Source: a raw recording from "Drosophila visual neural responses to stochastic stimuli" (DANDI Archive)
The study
The authors image neurons of the motion-detection circuit in the optic lobe of living fruit flies by two-photon microscopy while the flies view visual stimuli. They alter ion channel expression in single cell types to ask how the timing of excitatory and inhibitory inputs sets the speed tuning of motion detection.

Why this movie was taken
It is one of many raw recordings made to measure the response dynamics of individual cell types, and was not chosen for what it shows. This is a control female with no manipulation listed; other flies in the set have slowpoke RNAi or NaChBac in Tm3. Tm3 neurons, excitatory medulla inputs to T4, carry GCaMP6f (brighter when calcium rises). One greyscale fluorescence panel, 195 frames, 0 to 59.69 s, about 0.31 s apart; each averages 4 raw frames (6637-7416 of 10105) at a stated 13 Hz (the series header says 3 Hz, taken to be an error), so faster changes are blurred. Lightly smoothed, fixed contrast, enlarged 2x. Frames appear already motion-corrected, so black margins or jumps may occur; bleaching is uncorrected. Scale, orientation and the stimulus shown during the clip are not recorded. Horizontal stripes or uniform flicker are probably stray stimulus light.

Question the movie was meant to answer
How, if at all, does calcium in control Tm3 neurons change over time during a visual stimulus session?

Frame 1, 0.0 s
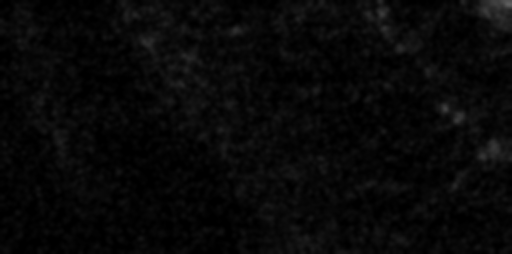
Tm3 neurons carry brightening signals through the fly's medulla, but not one cell per visual column: in EM reconstructions their wide collaterals in layers M1 and M5 gather input from several columns, and single cells cannot be assigned to one column (PMC5435463). From other work, each Tm3 has a cell body in the medulla cortex, arbors in the outer layers that gather input from L1 and other lamina neurons, an axon that branches again in the inner medulla, where its cholinergic terminals excite T4 dendrites, and an ending in the lobula. L1 hyperpolarizes to light and releases less inhibitory glutamate, so Tm3 depolarizes, calcium channels open, and GCaMP6f brightens. T4 compares such excitation with differently timed inputs to compute motion direction. This unmanipulated female supplies the normal Tm3 time course, against which altered potassium (slowpoke) or sodium (NaChBac) conductance can be judged.

At this moment most of the labelled processes appear to hold low calcium: they form only faint, broken bands barely above background. A pair of small bright spots, a weak string of puncta leading toward them and larger patches near one edge stand out, probably varicosities or terminals and, for the patches, perhaps denser arbor or cell bodies. One frame cannot separate higher calcium from more indicator or better focus, and earlier imaging may have bleached the sensor. Whether these spots are active depends on whether they change.

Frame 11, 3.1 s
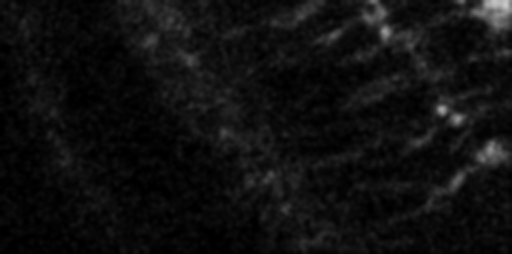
Calcium probably rises across the Tm3 population in the second half of this interval. The processes stay dim until about 1.5 s, with a faint showing of fine neurites near 0.9 s, then brighten by 2.2 s, ease slightly at 2.5 s and are brightest at 3.1 s. The paired varicosities, the patches at the edge, the roughly parallel neurites and, more weakly, the layered bands all gain signal while the spaces between stay dark, which argues against added stray light. The parallel neurites are probably axons of neighbouring columns linking synaptic layers.

If this is calcium, a widespread input, such as a light increase that relieves L1 inhibition, could depolarize many columns together. GCaMP6f usually decays within a fraction of a second to about a second, so the lasting rise would need continued or repeated influx. Tissue moving in depth is a serious alternative, because the set of visible neurites differs between frames; a return to baseline in the same structures would help decide.

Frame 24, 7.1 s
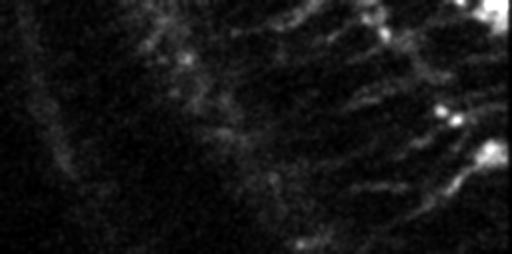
Tm3 calcium probably stays raised but rises and falls in repeated, shared bouts on top of that level, rather than holding one steady rise. The paired varicosities, the edge patches and much of the layered arbor dip at 3.4 s, brighten at 3.7 s, dim at 4.3 s, climb to 5.8 s, drop by 6.2 s and are brightest at 7.1 s. Even in the dips after 3.7 s the varicosities remain two to three times brighter than at the start, so calcium clears only partly between bouts. The fall after 5.8 s, about half the signal above rest within 0.3 s, is near the fastest GCaMP6f decay, and each rise would need fresh influx. Common drive from lamina inputs to a changing stimulus could synchronize many columns, but without the stimulus record this is a guess.

The last rise is uneven: the edge patches gain most, while the middle band roughly matches its 5.8 s level and a curved neurite beside the varicosities, clear at 5.8 s, fades. Cells may differ in drive, but a dark margin from motion correction shows late tissue movement, so a focus shift could explain part of this. Partial returns toward lower levels support calcium without excluding movement.

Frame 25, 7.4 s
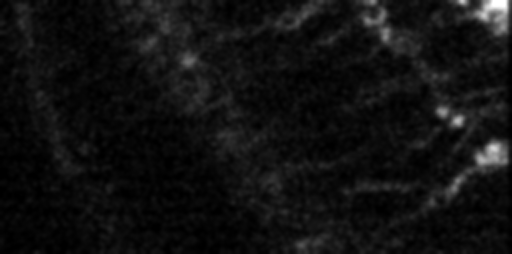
Tm3 calcium probably falls again across much of the labelled population, ending the bout that peaked at 7.1 s. Within one 0.31 s step, the paired varicosities lose perhaps a third of their brightness while staying in place, and the edge patches, the string of puncta and much of the middle layered band dim too. A shared fall this quick is plausible for GCaMP6f if influx stopped as common excitatory drive dropped, with pumps and exchangers clearing calcium. Small varicosities should clear quickly because they have a large membrane area for their volume.

The fall is not uniform. The nearly straight neurite below the varicosities holds much of its signal, and a thin oblique process beside them looks sharper while neighbouring neurites fade. Cells could differ in drive, but this reshuffling of fine processes more likely reflects a slight change in focal depth, so part of the dimming may be movement rather than calcium.

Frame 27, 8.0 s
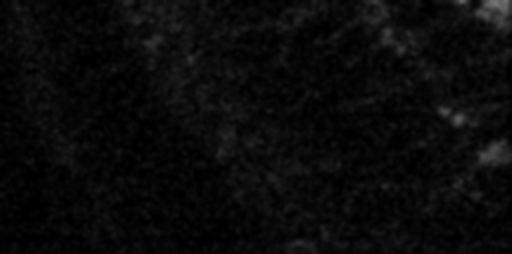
Tm3 calcium probably keeps falling toward rest across the whole labelled population. The paired varicosities, edge patches, puncta string and layered bands all dim together, with the larger loss by 7.7 s and a smaller one by 8.0 s. That slowing decline is what pumps and exchangers would produce once influx drops, and its pace fits GCaMP6f decay. A shared loss of excitatory drive, perhaps as the stimulus darkened, could silence many columns at once and reduce transmitter release onto T4, but neither is measured here.

The straight neurite that held its signal at 7.4 s loses most of it in the single step to 7.7 s, as fast as its neighbours fell. So its calcium was not cleared more slowly; its drive probably ended slightly later, or a brief focus shift kept it in view. The varicosities remain visible in place, probably because they hold more indicator or resting calcium. The edge patches lose fine texture and thin processes vanish, so some movement in depth remains possible.

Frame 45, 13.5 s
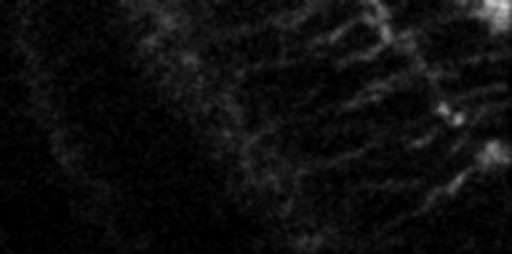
Tm3 calcium probably stays low until about 11.7 s and then restarts abruptly with a brief shared pulse at 12.0 s, when the varicosities, puncta string, edge patches, neurites and both layered bands all brighten within one 0.31 s step. The pulse partly fades from 12.3 to 12.9 s, and a second, larger rise follows by 13.5 s, with the parallel neurites, oblique process leading to the varicosities, middle layered band and, weakly, the far band all standing out while the gaps between stay dark. The varicosities are faintest near 10.8 to 11.4 s, so the 8.0 s level was not yet rest, as I had implied. Their later recovery means bleaching cannot explain that dimming.

A sharp start followed by partial decay and renewed rise suggests separate pulses of depolarization, perhaps from renewed lamina drive, rather than one slow build-up, since GCaMP6f itself rises within a fraction of a second. All the compartments start in the same frame, so any spread of calcium or voltage along the cells is too fast for this sampling. The varicosities hold their place, but the sharper neurites leave a focus shift as a possible contributor.

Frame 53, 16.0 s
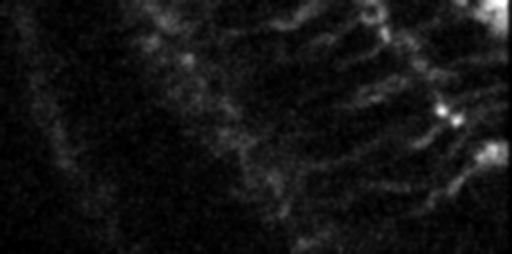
Tm3 calcium probably goes through two more short, shared bouts. The paired varicosities, edge patches, neurites and both layered bands dim at 13.8 s, brighten sharply by 14.5 s, dim again by 15.1 s and recover through 15.7 s to 16.0 s, when the varicosities are brightest. Repeated pulses of lamina drive, each followed by calcium clearance, would explain this.

At 14.8 s the thin neurites have already lost about a third of their signal above rest, while the varicosities, puncta string, edge patches and middle band keep most of theirs. That weakens my suggestion that small varicosities clear fastest; stronger influx or more calcium-binding indicator could prolong the signal in these denser arbors. The brighter member of the pair also switches between 14.5 and 16.0 s, so they may belong to differently driven cells. However, the motion-correction margin shows tissue movement, and a focus shift could produce both the switch and some dimming.

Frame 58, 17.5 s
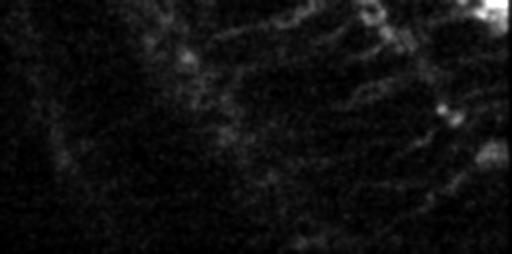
Tm3 calcium probably stays raised until about 16.9 s and then falls across most of the population. Repeated lamina drive arriving before GCaMP6f has decayed could sustain such a plateau, and the fall would follow when that drive weakens and pumps clear calcium. The paired varicosities stay bright through 16.6 s and then decline steadily, having lost about half of their signal above rest by 17.5 s, as the puncta string, parallel neurites and both layered bands also dim.

The cells do not all follow one time course. The patch with the thick neurite fades along with the varicosities, but the brighter edge patch and the puncta string climb to their highest at 16.9 to 17.2 s, while the varicosities are already falling. They turn down only at 17.5 s, and the unsaturated parts of the bright patch show the same late peak and fall, so display saturation is not the reason. Neighbouring cells view different points in space, so local stimulus differences could stagger their calcium, but a slight tilt or focus shift could do the same.

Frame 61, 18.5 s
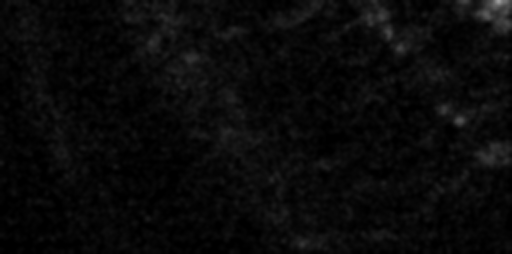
Tm3 calcium probably falls back toward its low level across the whole labelled population, with no new bout in this second. The paired varicosities lose most at 17.8 s and then decline more slowly, as expected if influx has largely stopped and pumps and exchangers are clearing calcium while GCaMP6f releases it. The parallel neurites and both layered bands almost disappear by 18.5 s, and the puncta string shrinks to a few weak spots. A longer pause in lamina excitation, perhaps during a dark phase of the stimulus, could explain this shared silence.

The brighter edge patch, which still looked strong at 17.5 s, now fades clearly, so its apparent persistence reflected either a later fall or display saturation rather than lasting activity. The varicosity nearer the puncta string dims more than its partner, reversing their order again. Different drive or clearance could cause this, but the loss of fine texture leaves a small focus shift possible.

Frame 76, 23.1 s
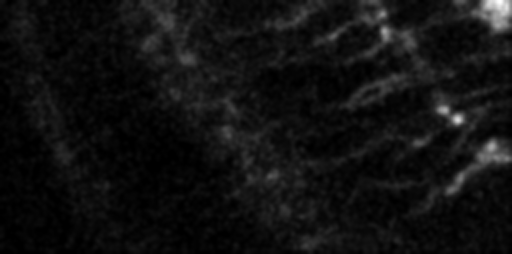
Tm3 calcium probably stays low for about three seconds and then rises again across the labelled population. The paired varicosities are faintest near 20.0 s, so 18.5 s was not quite the low point, and they stay weak through 21.8 s. By 22.2 s they, the puncta string, the parallel neurites and the edge patches all brighten; most ease slightly at 22.8 s, and by 23.1 s they are stronger still, with a smaller gain in both layered bands. Renewed lamina excitation after a quiet phase could reopen calcium channels in many columns together. This second long lull and recovery, after the one near 10.8 s, hints at slow alternation in drive, but two examples cannot establish a rhythm.

The patch nearer the varicosities is continuous with a thick neurite that brightens with it, so it probably belongs to an arbor or a cell body with its process. The varicosities exchange rank again, the one nearer the puncta string leading at 22.2 s. That could reflect different drive, but the sharper neurites leave refocusing as a contributor.

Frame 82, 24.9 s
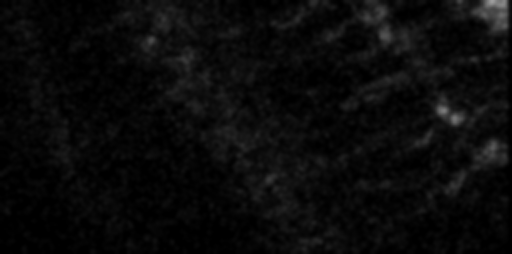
Tm3 calcium probably holds at a raised, uneven level for about another second, peaks near 24.0 s and then falls across the population. The layered bands and edge patches dip slightly at 23.4 s while the paired varicosities barely change together; the varicosities are brightest at 24.0 s, drop by 24.3 s, pause at 24.6 s and fall again by 24.9 s, when neurites, edge patches and both layered bands are all weaker. A stepped decline suggests that a little late influx, perhaps from weaker lamina drive, briefly offset clearance before pumps and exchangers took over.

The patch with the thick neurite does not share the 24.0 s peak: it is strongest at 23.1 s and mostly fades from there, so its cell may have received its drive earlier. The varicosities' rank order now flips within single 0.3 s steps, so the exchanges I tied to different drive are more likely noise or small movement. A correction margin and softer neurites at 24.9 s mean that movement may exaggerate the final drop.

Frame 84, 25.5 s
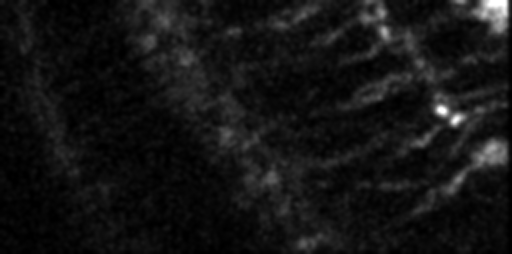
Tm3 calcium probably surges again across the whole labelled population, cutting short the decline seen at 24.9 s. The paired varicosities gain strongly by 25.2 s and brighten further by 25.5 s, while the edge patches, puncta string, parallel neurites and both layered bands rise with them; the far band is still dim but about doubles, as the middle band does. A near-synchronous rise within 0.6 s is fast enough for GCaMP6f if lamina drive returned to many columns together and reopened calcium channels before clearance was complete.

The patch with the thick neurite, which missed the 24.0 s peak, now rises with the others, so its earlier lag was not a fixed property of its cell. The puncta now form a chain reaching the varicosities and crossing the parallel axons, suggesting that both belong to one synaptic layer spanning several columns. The neurites also sharpen and the varicosities become more compact, so refocusing after the movement at 24.9 s probably exaggerates the rise.

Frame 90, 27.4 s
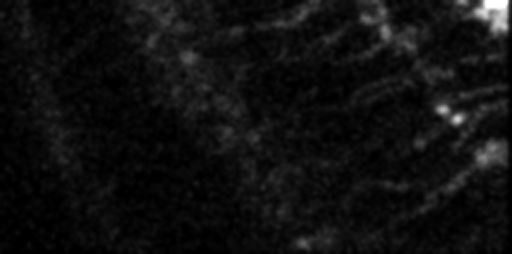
Tm3 calcium probably falls, rebounds and starts falling again across the labelled population. The paired varicosities stay bright to 25.8 s, lose much of their signal by 26.2 s, barely recover at 26.5 s, surge by 26.8 s, hold through 27.1 s and dim again by 27.4 s. The puncta chain, neurites and middle band broadly follow, more weakly. Lamina drive arriving in pulses over a second apart would let pumps and exchangers partly clear calcium between bouts. Uneven spacing from earlier peaks could reflect an irregular stimulus, though sparse sampling could also make regular drive look uneven.

Several neurites remain well defined at 26.2 s while the varicosities dim in place, so this fall is harder to blame on focus than earlier ones. By 27.4 s the process leading from the varicosities shrinks to a faint spot, yet the brighter edge patch stays strong; slower clearance, saturation or slight movement could explain that difference.

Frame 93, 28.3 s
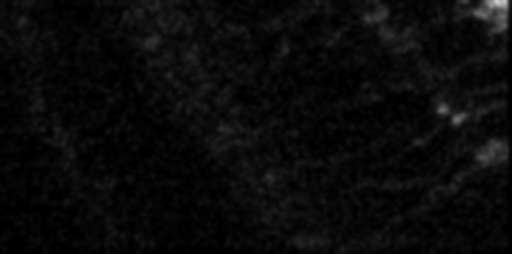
Tm3 calcium probably keeps falling toward its low level across the labelled population, with no rebound like the one at 26.8 s. By 27.7 s the middle band, parallel neurites and puncta chain lose roughly 40 to 60 per cent of their signal above rest, whereas the paired varicosities lose about 30 per cent and drop more by 28.0 and 28.3 s, staying in place. The varicosities trail the thinner processes modestly here, so they may contain more calcium-binding indicator or receive longer influx; being brighter, they also simply stay above background longer. A pause in lamina drive would let pumps and exchangers clear calcium in many columns together.

The brighter edge patch also fades, with its largest drop by 28.0 s, so its strength at 27.4 s was a delayed fall, as at 18.5 s. The process leading from the varicosities partly reappears at 27.7 s as neighbours dim, which points to slight refocusing rather than calcium.

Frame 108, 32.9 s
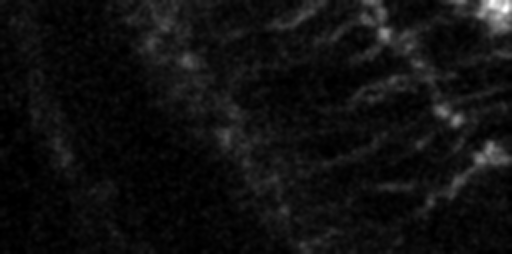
Tm3 calcium probably sinks to a third long lull and then climbs strongly across the labelled population. The paired varicosities are faintest near 29.8 s, while neurites, edge patches and both layered bands stay weak through 31.4 s. By 32.0 s the puncta chain, nearby neurites, brighter edge patch and both layered bands brighten, and by 32.9 s the varicosities and the patch with the thick neurite join them. Lulls near 10.8, 20.0 and now 30 s, roughly 9 to 10 s apart, strengthen the earlier hint of slow alternation. Alternating quiet and active stimulus periods could explain it by removing and restoring lamina drive, with the shorter bouts riding on the active periods, but the stimulus is unknown.

At 32.0 s the chain recovers while the varicosities barely change, so these sites may receive drive at different times. A correction margin at 29.8 s and much sharper neurites at 32.9 s leave movement as a contributor, though the shared gain in distant layers favours calcium.

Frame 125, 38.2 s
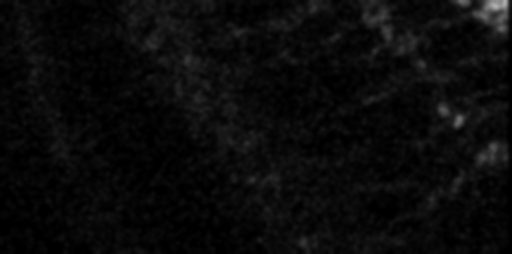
Tm3 calcium probably stays raised for about four seconds, with shared dips inside that period, and then falls together across the labelled population. The paired varicosities brighten by 33.8 s, dip at 34.5 s, stay strong from 34.8 to 36.9 s apart from a brief drop at 36.0 s that every structure shares, weaken by 37.2 s and have lost most of their signal by 37.8 s; by 38.2 s the neurites, edge patches and both layered bands have faded too. GCaMP6f decays too fast to hold such a plateau alone, so influx must continue or repeat, and the dips fit repeated pulses with partial clearance. Similar falls near 8, 18 and 28 s make a slow cycle of roughly 10 s much more likely, perhaps set by a repeating stimulus that gives and withdraws lamina drive.

The cells do not all decline together: at 37.2 s the brighter edge patch, a punctum at the far end of the chain and the far band are still rising or at their highest, when the varicosities are already falling. Cells viewing different points could explain this. A motion-correction margin leaves tissue movement as a contributor, but losses in separate layers favour calcium.

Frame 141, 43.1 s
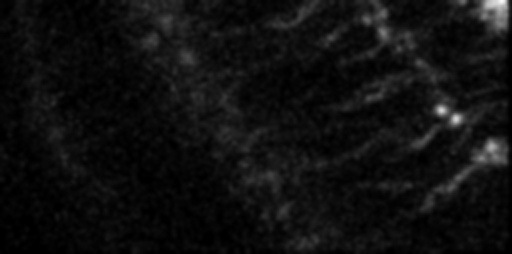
Tm3 calcium probably sinks through a fourth lull and then restarts in two steps across the labelled population. The paired varicosities are faintest near 40.9 s, when neurites and both layered bands almost vanish. A slight recovery from 41.5 s precedes a sharp shared rise at 42.2 s; that pulse fades at 42.5 to 42.8 s, and a stronger one follows by 43.1 s in the varicosities, both edge patches, neurites and bands. Onsets seen near 2, 12, 22, 32 and now 42 s, each followed by about 5 s of activity, make a 10 s cycle with roughly equal active and quiet halves very likely. In other work Tm3 responds transiently to brightening, so an active half probably contains repeated light increases, each renewing lamina drive, rather than one steady light step.

At 42.2 s some neurites near the chain are already close to the level they reach at 43.1 s, while the varicosities, thick neurite and its patch gain much more in the second pulse. Different drive to different cells could cause this. Sharper neurites leave refocusing possible, but this regular recurrence makes random drift an unlikely main cause.

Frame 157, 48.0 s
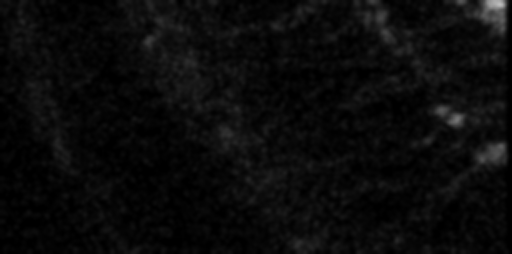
Tm3 calcium probably stays raised for about three more seconds, reaches a shared peak near 46.5 s and then collapses across the labelled population. Within the raised period, a brief dip at 44.3 s is shared by the varicosities, edge patches, neurites and both bands, and most structures recover by 44.6 s, as expected of pulsed drive with partial clearance. At the peak the neurites, puncta chain and both layered bands are near their strongest of the interval. They weaken by 47.1 s, and by 48.0 s most neurites nearly vanish and the edge patches dim. This fall arrives on the 10 s schedule set by those near 8, 18, 28 and 38 s, further supporting a repeating stimulus that withdraws lamina drive while pumps clear calcium.

The two varicosities part company here: the one nearer the chain falls from 46.8 s with the neurites, while its partner holds its full signal through 47.4 s before fading in place. A cell receiving drive slightly longer could do this, whereas clearance slowed in varicosities generally would affect both; slight refocusing remains possible. The far band still shows weakly at 48.0 s, perhaps from slower clearance or a small tissue shift.

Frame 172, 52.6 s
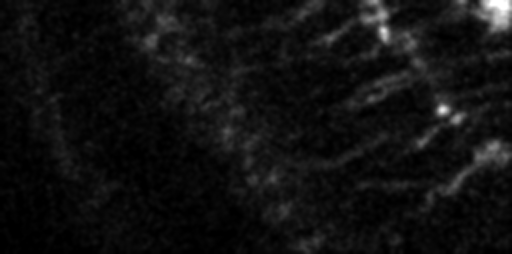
Tm3 calcium probably stays low through a fifth lull and then surges across the labelled population. The paired varicosities dim sharply by 48.6 s, flicker slightly at 49.5 s and remain weak through 52.0 s, while most neurites nearly vanish. From 52.3 s, and strongly by 52.6 s, the varicosities, puncta chain, parallel neurites, edge patches and middle band all brighten, and the dimmer far band nearly doubles. This rise meets the 10 s schedule, so renewed lamina drive from a repeating stimulus remains the best explanation. Such a strong recovery also argues against bleaching as the cause of the lull.

The varicosities and neurites begin to rise in the same frame, as expected if electrical drive reaches all compartments faster than this sampling. The varicosity nearer the chain gains most, perhaps through stronger local drive. The thick neurite stays faintly visible during the lull, probably from resting indicator, whereas the sharpness of many neurites at 52.6 s means slight refocusing could exaggerate the surge.

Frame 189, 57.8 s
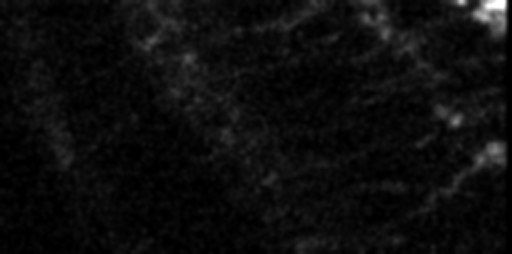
Tm3 calcium probably stays raised for a sixth active phase of about four to five seconds, then collapses across the labelled population on the 10 s schedule. The paired varicosities and puncta chain dip near 53.5 s, climb through 54.5 s to a peak at 55.4 to 55.7 s, ease from 56.0 to 56.6 s and recover by 56.9 s, so lamina drive probably arrives in repeated pulses rather than as one steady input. Most of the collapse comes in one step by 57.5 s, and by 57.8 s the varicosities, chain, parallel neurites and middle band have all dimmed strongly, as expected if that drive stops and pumps clear calcium.

The varicosities now fall slightly ahead of the bands and patches, so slower clearance is not one of their consistent properties. The brighter edge patch instead climbs to its highest level at 57.2 s, when the varicosities have already begun to fall, so its cell may be driven later. It, the thick neurite with its patch and the far band keep about half of their 57.2 s signal above rest at 57.8 s. Sideways displacement is similar from 56.0 to 57.8 s, so it does not explain the collapse, though a depth shift could add to it.

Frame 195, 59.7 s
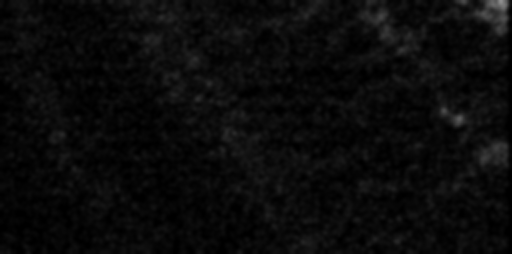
Tm3 calcium probably settles into a sixth lull across the labelled population, with no new bout. Most of the loss comes by about 58.5 s and little changes afterward, the slowing decline expected if lamina drive stays off while pumps clear calcium. The parallel neurites and both layered bands sink almost into background and the brighter edge patch loses most of its remaining signal by 58.5 s, while the paired varicosities dim only modestly in place, their small late changes being no larger than noise. Their remaining signal is probably resting indicator.

The thick neurite is clear until 58.5 s but nearly gone by 59.1 s, so its signal at 57.8 s was mainly a later fall, or a small depth shift, rather than resting indicator.

Over this minute, control Tm3 calcium appears to alternate between roughly 5 s of pulsed activity and 5 s of quiet. A repeating stimulus is the likeliest cause, but the missing stimulus record leaves response delay and contrast preference undetermined.

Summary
Tm3 neurons collect lamina input in the outer medulla and, from other work, excite T4 dendrites through inner-medulla terminals (PMC5435463). Depolarization opens calcium channels, so GCaMP6f brightens; pumps then clear calcium when drive stops. Over this minute, calcium in the labelled population probably alternated between about 5 s of activity and 5 s of quiet, with a period of 10.0 s. Shared rises began near 2, 12, 22, 32, 42 and 52 s, and falls came near 8, 18, 28, 38, 48 and 58 s. Active phases contained shorter bouts, with peaks near 14.5, 24.0, 25.5 and 26.8 s; two phases opened with a brief pulse, at 12.0 and 42.2 s, that faded before the main rise. The paired varicosities, puncta chain, parallel axons and layered bands mostly rose and fell together while unlabelled background stayed flat, as expected if many cells share lamina drive and not if stray light leaked in. Active levels did not decline over the minute, so bleaching did not dominate. Sideways displacement followed brightness only weakly, so drift would not readily produce this cycle, though depth shifts altered which fine neurites were visible.

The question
The movie answers this partly. Calcium in control Tm3 neurons probably changes repeatedly, cycling every 10 s with faster bouts inside each active phase. The low state at 0.0 s, active state at 13.5 s, late fall at 38.2 s and final lull at 59.7 s show the range; 24.9 s is only a dip, since calcium surges again by 25.5 s. Three other control recordings, one from this fly, also cycle at close to 10 s with about half of each cycle active, which favours an imposed stimulus. The missing stimulus record still leaves delay, contrast preference and visual origin unproven. Movement, averaging and the uncertain frame rate prevent precise kinetics, and one clip without a manipulated comparison cannot show what slowpoke or NaChBac changes.

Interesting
First, the brighter edge patch reaches half-fall later than the varicosities in all six cycles, by about 0.3 s on average and most clearly near 17.5, 37.2 and 57.2 s. Its unsaturated parts show the same delay, so saturation is not the cause. Its cells may view another point in space or clear calcium more slowly. Confidence is moderate for the delay, low for its cause. Traces aligned to full-field and local flashes would separate these causes.

Second, bouts roughly 0.6 to 1.5 s apart ride on active phases, especially between 23 and 28 s. They are shared by separate layers, but their timing does not clearly repeat from cycle to cycle, so a stimulus origin is unproven and depth movement may contribute. Confidence is moderate for bouts, low for their cause. Aligning unaveraged frames with the stimulus, then silencing L1, would test this.

Third, the far band rises about 2.6-fold from quiet to active, against three-fold in the middle band and four- to six-fold in many neurites, the puncta chain and the varicosities. Straight, regularly spaced processes join the far and middle bands without crossing, unlike the medulla-lobula axons of the second chiasm (PMC6797552), so the far band is probably another medulla layer rather than the lobula, a guess. Calcium entry there may be weaker. Confidence is low because depth, haze and indicator amount differ. A co-expressed red marker and fractional fluorescence changes by layer would test this.

